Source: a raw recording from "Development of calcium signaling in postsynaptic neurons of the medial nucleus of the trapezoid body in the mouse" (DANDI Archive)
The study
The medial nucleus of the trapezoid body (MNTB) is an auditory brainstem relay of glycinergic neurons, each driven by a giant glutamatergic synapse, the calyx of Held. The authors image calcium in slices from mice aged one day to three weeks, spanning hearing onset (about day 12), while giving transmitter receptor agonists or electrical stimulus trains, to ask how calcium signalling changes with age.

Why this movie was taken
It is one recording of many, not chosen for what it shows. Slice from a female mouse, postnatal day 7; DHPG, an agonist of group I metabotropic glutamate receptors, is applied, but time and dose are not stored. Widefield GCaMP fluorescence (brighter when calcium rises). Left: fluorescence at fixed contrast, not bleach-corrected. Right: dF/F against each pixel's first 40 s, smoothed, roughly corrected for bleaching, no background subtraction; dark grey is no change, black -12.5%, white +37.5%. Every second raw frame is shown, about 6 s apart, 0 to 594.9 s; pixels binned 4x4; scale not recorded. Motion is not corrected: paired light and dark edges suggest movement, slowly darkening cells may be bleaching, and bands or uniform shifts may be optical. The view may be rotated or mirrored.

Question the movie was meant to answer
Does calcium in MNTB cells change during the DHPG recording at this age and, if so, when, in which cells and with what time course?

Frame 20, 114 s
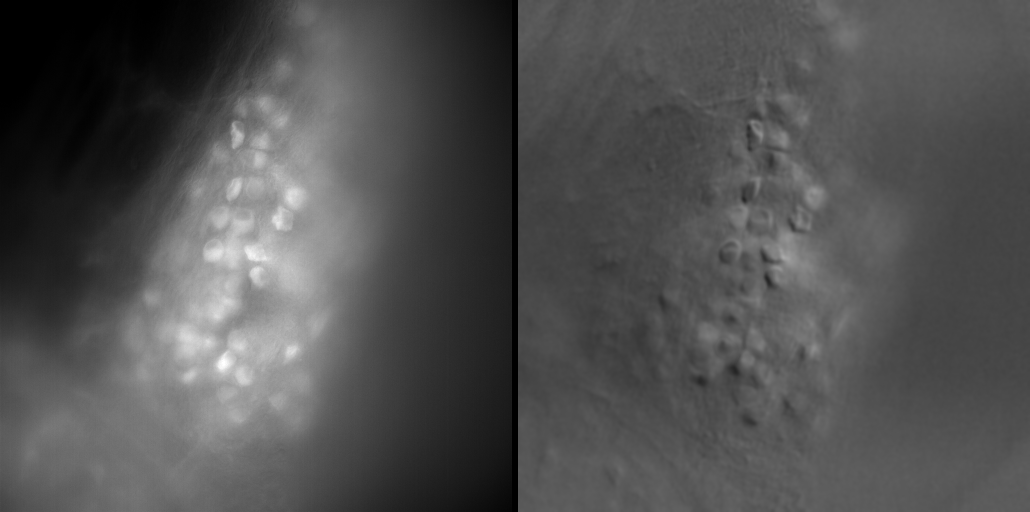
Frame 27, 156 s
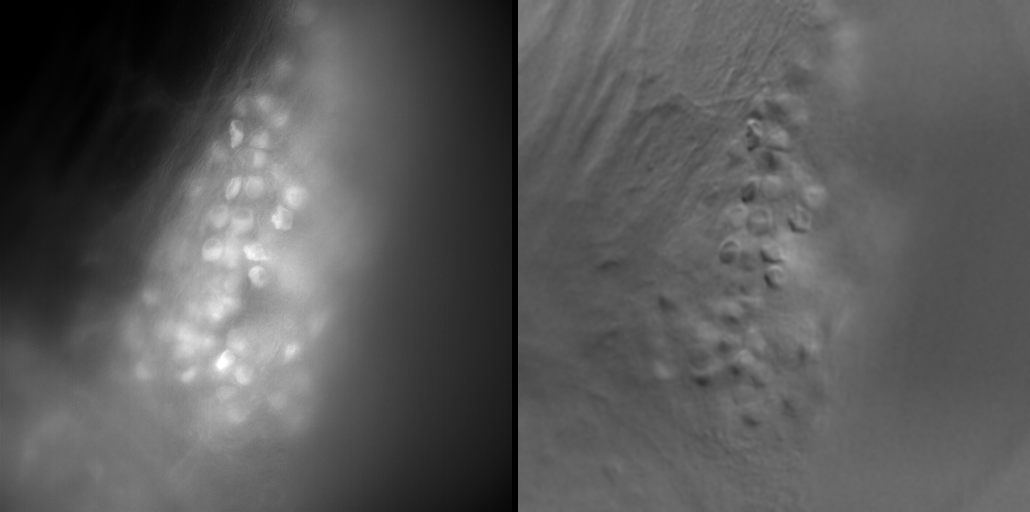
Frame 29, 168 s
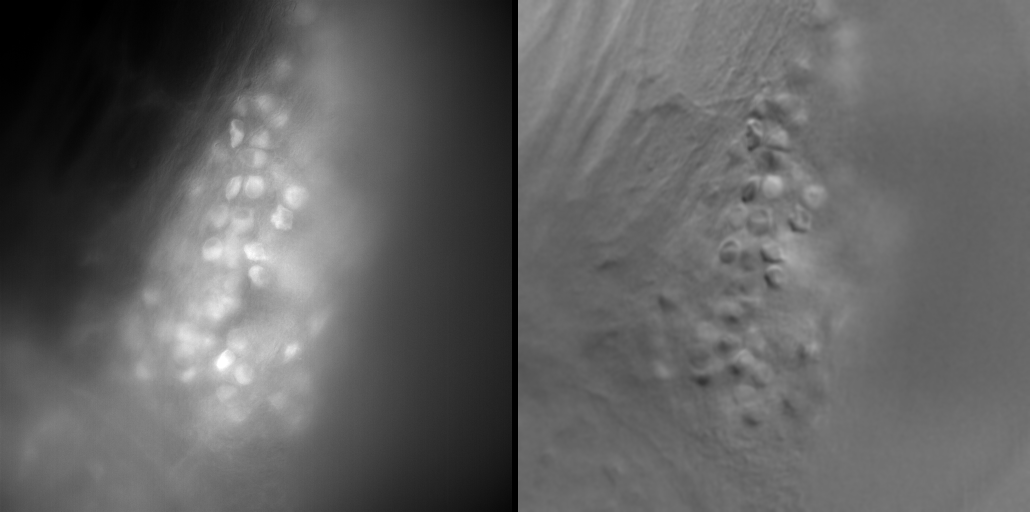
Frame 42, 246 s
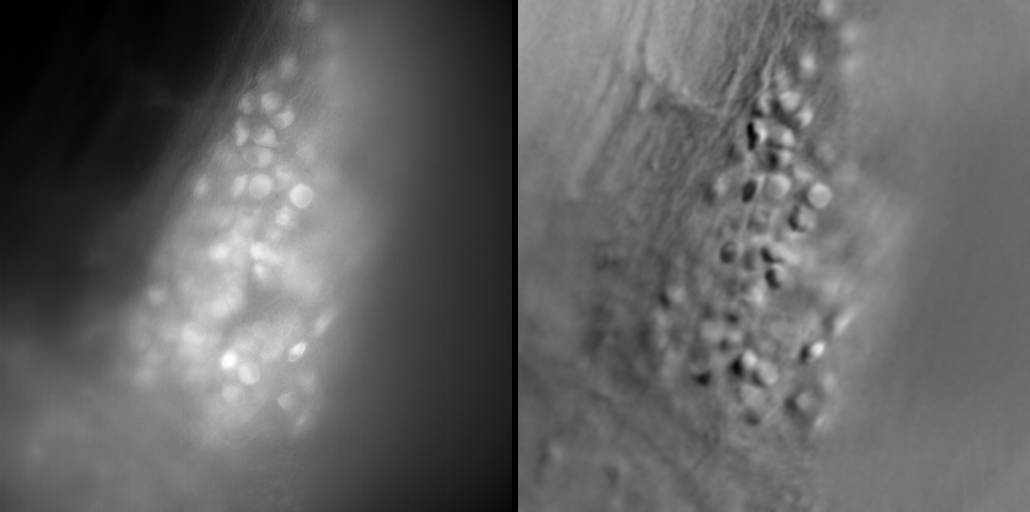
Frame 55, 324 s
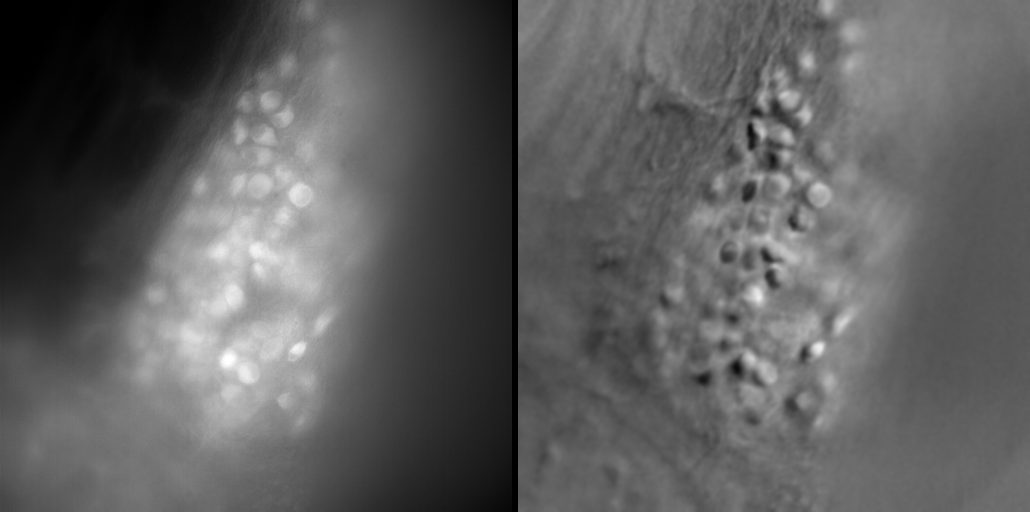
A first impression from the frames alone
Field-wide light arrives and leaves like a solution exchange, and two somata start their transients as it arrives. Seen: light not centred on cells spreads at about 150-185 s and is withdrawn at about 305-345 s. Two somata at opposite ends of the nucleus begin rising about 15 s apart as it arrives. The notes report similar light at nearly the same times in another P7 DHPG recording. Inference: it may be an unrecorded mark of bath exchange, which would place DHPG in time and make the rises before about 115 s spontaneous. Two cells are too few to exclude chance, and the light itself is probably optical.

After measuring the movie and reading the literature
Extra light in two recordings matches drug timing
In two of five recordings labelled as drug applications, a nearly even extra glow covers the field for about three minutes, close to the published drug exposure; it looks optical rather than cellular, its cause is untested, and nerve cells do not start brightening with it more often than chance.

The decisive test, changing solution without drug, is not in the available movies. What follows is an optical observation in two of five DHPG-labelled recordings, with an inferred cause.

The first reader saw light fill the field and leave. It is there. In dark margins the raw signal steps up by about 217 units between 156 and 320 s; another P7 slice, rec_16244303, does so by 69 units between 146 and 336 s. If labelled tissue or the lamp had brightened, bright places should gain most, with a slope near +0.06. Instead slopes run from -0.024 to +0.019 depending on margin and window, and fine texture does not grow with the light. The light is therefore nearly, not perfectly, additive. It looks strongest over dim fibres because dF/F divides a similar amount by a small baseline.

The paper perfused DHPG for 3 min, through a 0.5 mL chamber at 2-3 mL/min (chamber and flow are in the Methods). Plateaus of 165 and 191 s are close to this, though neither equals 180 s within fit error. I infer, at about 0.6, a bath origin; stray light during switching is the main rival. Against it, the P21 and P22 recordings lack the plateau although a simulated 70-unit step is recovered in both. In the remaining P7 file such a step would be missed, so it decides nothing. Batch, line or day may matter; none is recorded in what I read.

The cellular half does not hold up. The two somata are real: their rises are compact and begin at about 144 and 162 s. But five other somata rise just as cleanly at about 12, 18, 36, 48 and 487 s. Four of seven rises therefore come before the light. The excess at 140-200 s is not significant (p 0.08-0.25), and 0 of 80 ROIs rise at the step in rec_16244303. A delayed response is not excluded: in rec_16244115 most rises come at 200-320 s, without a detectable mark. If the light times the drug, the four early rises were not drug-evoked; that depends on the untested step.

One practical point remains. The plateau equals 2.7% and 3.2% of somatic baseline, against a published P7 mean of 9.3%, and no background subtraction was described where I read. Antagonists largely abolished the published response, so this is a caution for reusing these files, not a correction of the paper. The nearest paper opened is the source itself, PMC13679670, which does not report the light. I score it as an artefact with modest practical value.

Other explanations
1. Room or stray light during line switching (about 0.2): near-additive fits, and it could occur in only some files; against, edges last tens of seconds and the off edge is slower. 
2. Diffuse calcium from out-of-focus GCaMP tissue (about 0.1): slow edges fit; against, cell-poor margins gain as much as or more than tissue, and soma minus surround does not rise at the step (median -40 units of 35 ROIs; -17 of 69). 
3. Lamp, focus or meniscus change (about 0.06): focus does drift (texture correlation falls to 0.88 over the main on-step), so texture alone is imperfect evidence; lamp dips are brief and banded. 
4. Tissue flavin fluorescence (under 0.05): should follow tissue. 
5. Onset of DHPG-evoked somatic calcium at the step: for, 2 of 7 large rises; against, 4 of 7 came earlier, no significant excess, 0 of 80 in rec_16244303. A delayed response is not excluded: in rec_16244115, 13 of 18 rises at the 1.5% threshold fall in 200-320 s.

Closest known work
PMC13679670 (opened, passages): the source; same experiment, gives the 3-min application; does not report the light. 
PMC2699468 (opened, passages): a commercial DHPG batch with mGluR-independent effects; same drug and batch dependence, but no fluorescence was found in the passages. 
PMC7322130 (opened, passages): background biases CCD calcium measurements; cellular background and ratiometric dye, not a bath step. 
PMC13526941 (not opened, abstract only): intrinsically fluorescent drugs as an imaging artefact; other drugs, other cells. 
Solutions raising background fluorescence is established practice knowledge. What remains new is only the observation in two archive files and its possible use as a time mark; 8 searches found no report of it.

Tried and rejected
My first draft treated the rises at 12-18 s as baseline-edge effects and the rises before light as mixed with drift; the shape test shows 7 of 7 are compact, so both statements are withdrawn. It also counted rec_16244115 as a clear negative; the simulated-step test shows it is insensitive below about 2%. Lamp gain and a travelling front were not supported. Free fits in rec_16244115 and at P21-22 gave unphysical or unrelated edges. In the main movie the extrapolated pre-step trend gives negative excess (-1.6 to -13% for somata) because brightness was already rising before the step; this gives no support for a somatic 3% there. 
Could processing make it? The raw-unit analysis used the left panel, so the right panel's bleach correction and smoothing cannot. One frame in two and 4x4 binning only limit timing to about 6 s. Clipped dark pixels were excluded, including most of the top-left corner in the main movie. The 8-bit scale is about 26 and 8 units per level, so the steps are about 8 levels. Averaging over pixels cannot create a step shared by separate margins. The widefield view mixes depths, so bath and tissue light cannot be separated directly.

